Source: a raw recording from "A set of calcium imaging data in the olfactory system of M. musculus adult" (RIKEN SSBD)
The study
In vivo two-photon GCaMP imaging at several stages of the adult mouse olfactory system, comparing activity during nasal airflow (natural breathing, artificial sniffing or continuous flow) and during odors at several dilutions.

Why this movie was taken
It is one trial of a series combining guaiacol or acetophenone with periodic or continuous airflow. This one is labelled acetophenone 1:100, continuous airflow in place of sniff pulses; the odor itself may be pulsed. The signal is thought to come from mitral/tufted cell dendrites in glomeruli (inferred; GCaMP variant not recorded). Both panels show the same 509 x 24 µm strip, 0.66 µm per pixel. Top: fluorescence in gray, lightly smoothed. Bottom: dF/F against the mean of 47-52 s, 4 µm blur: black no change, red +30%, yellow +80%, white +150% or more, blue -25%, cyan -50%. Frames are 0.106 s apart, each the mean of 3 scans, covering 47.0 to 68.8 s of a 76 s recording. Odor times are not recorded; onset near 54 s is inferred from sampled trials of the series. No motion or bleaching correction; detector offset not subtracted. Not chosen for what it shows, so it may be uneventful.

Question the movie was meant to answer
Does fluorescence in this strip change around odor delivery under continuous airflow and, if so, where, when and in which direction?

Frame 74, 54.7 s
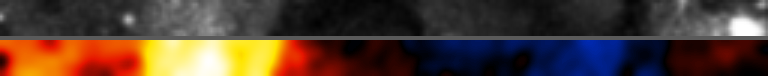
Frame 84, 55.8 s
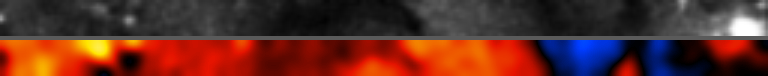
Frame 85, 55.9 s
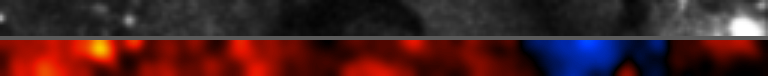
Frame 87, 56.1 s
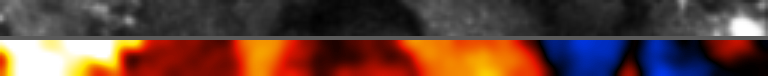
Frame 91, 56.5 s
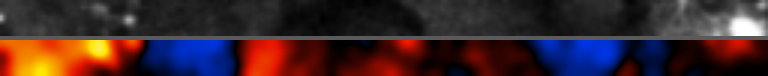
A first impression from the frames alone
The first and strongest responder switches within about 1.5 s to suppression that outlasts the odor pulses by at least eight seconds. Frames: this neuropil reaches about +80 to +150% at 54.7-55.0 s, falls to about +30% by 55.8 s, is below baseline by 56.3-56.5 s, sinks to about -35% near 61.5 s, and is still near -27% at 68.8 s with a sharp border against the narrow band. Established: receptor neurons adapt, and glomerular habituation can originate in them. Inference: if airflow or spontaneous firing normally drives this tuft, sensory neurons silenced by adaptation or depolarization block could carry it below rest; very slow inhibition is the alternative. The suppression lasts much longer than the excitation that preceded it, and the background does not explain it.

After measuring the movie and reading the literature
Strongly driven glomerulus goes quiet, stays quiet
In one odor trial in one mouse, a cluster of nerve endings in the brain's smell center responded hard to the first puffs, fell below its resting level within about 1.6 seconds, stopped following the remaining puffs, lost most of its spontaneous flicker, and had barely recovered eight seconds after the odor ended.

What limits this finding comes first. It is one patch in one acetophenone trial; no repeat was available, and no test of cause could be run. The four other movies use guaiacol, and in none of them does this patch switch (0 of 4).

What is seen: at 54.7 s the patch brightens to about +300%, crosses its resting level 1.6 s later, keeps falling through the remaining pulses, reaches -64% near 61.5 s and is still at -51% eight seconds after the odor. Percentages are smaller on the colour scale because of the offset, but the course is the same. The patch flickers as one unit separate from the adjoining band, so it is probably one glomerulus. It shows no pulse-following beyond the bleed from its far-left neighbour, calibrated in guaiacol trials, although far-left and middle regions follow the pulses to the end. Its shared flicker falls about twelve-fold; dimming alone would predict that, so it agrees with lost activity without proving it. "First" in the claim is a tie and "strongest" is true only of first-pulse brightness.

Could processing make this? Averaging three scans and a 4-micron blur cannot create a ten-second fall with a sharp border and a rise across it. The offset and clipped black level change its size, not its sign. The 24-micron strip is a slice, so other parts of the glomerulus are unseen, and the excerpt ends before recovery. A small residual focus change or blood signal cannot be excluded without a calcium-insensitive channel, but a bright spot beside the patch stays in place and the patch varies little in the other movies.

Cause is untested. I favour lost sensory drive through adaptation or depolarization block (about 50%), with slow presynaptic or intraglomerular inhibition close behind (about 38%). For the first: weak drive by guaiacol gives only a -10% dip, a region suppressed without excitation recovers quickly after odor, and the band falls silent and then becomes active after the odor, as if leaving block. Against it: strong drive does not generally silence. Only 2 of 6 strongly driven regions fell below rest during acetophenone and 0 of 16 during guaiacol; the far-left glomerulus was driven harder and kept responding; and one sniff-driven region sank by 38-47% without strong odor excitation.

Nearest opened paper: PMC8059884, which reports adapting and biphasic glomeruli and links M/T suppression to reduced glutamate. Left as new are the eight-second persistence after odor and the adjoining late excitation. The source paper could not be read.

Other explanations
1. Slow intraglomerular or presynaptic inhibition (GABA-B/dopamine, or loss of external tufted drive) recruited by the early response: about 38%. For: bounded by the glomerulus; explains all of N1; not every strong responder need recruit it. Against: little recovery over 8 s; band's late excitation not obviously explained. Not tested.
2. Lateral inhibition: about 5%. For: R580 and R660 drop at odor onset. Against: R580 recovers at odor end; N1 stays low after neighbours are quiet.
3. M/T-intrinsic or state change (long down state): about 5%. For: in guaiacol periodic trials R660, a sniff-driven region, sinks to -38 to -47% by the end with no large odor response first, and in the main movie it shifts by +19% before odor, so slow sub-baseline changes do occur without strong odor drive; prolonged mitral bursts and silences are reported (PMC4254087, abstract only). Against: abrupt, odor-locked start here.
4. Artefact: about 2% (bleed, focus, bleaching, blood, scaling), see full report; a calcium-insensitive channel does not exist.

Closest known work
Nearest opened: PMC8059884 (passages). Same: mouse M/T dendrites, higher concentration gives strongly adapting responses, 3.5% of glomerulus-odor pairs biphasic in glutamate, suppression tied to reduced input with sensory adaptation proposed. Left as new here: suppression followed for 8 s after odor end, absent pulse-following, and late excitation of the adjoining band; one trial.
PMC4585128 (opened, passages): after 30 s odor, responses reduced for up to 4 min, attributed to sensory neurons. Differs: tests responses, not resting level.
PMC7198493 (opened, passages): OMP-null receptor neurons burst then fall silent. Differs: slices, knockout.
PMC13116878 (opened, passages): resting glomerular activity depends on spontaneous and airflow-evoked receptor firing and on cholinergic input.
PMC11908152 (opened, passages): the most sensitive M/T glomeruli decline at higher concentration, explained by inhibition. Supports rival 1.
PMC12236928 (opened, passages): suppression lasting >180 ms. Differs in timescale.
PMC8127944 and PMC6397952 (opened): nothing relevant in the passages searched.
Lecoq 2009 (PMC6666444): tried, not open; title suggests it is a close ancestor.

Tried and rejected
First flicker test leaked the odor onset into baseline; replaced by within-window detrending. Flicker loss as independent proof of silencing: dropped, since proportional dimming predicts it. Surviving pulse response in N1: attributed to bleed after calibration against guaiacol trials. "Strong drive silences glomeruli" as a rule: rejected, 2 of 6 and 0 of 16. N1 and band as one glomerulus: rejected. Drift, focus, bleaching, scaling: rejected.

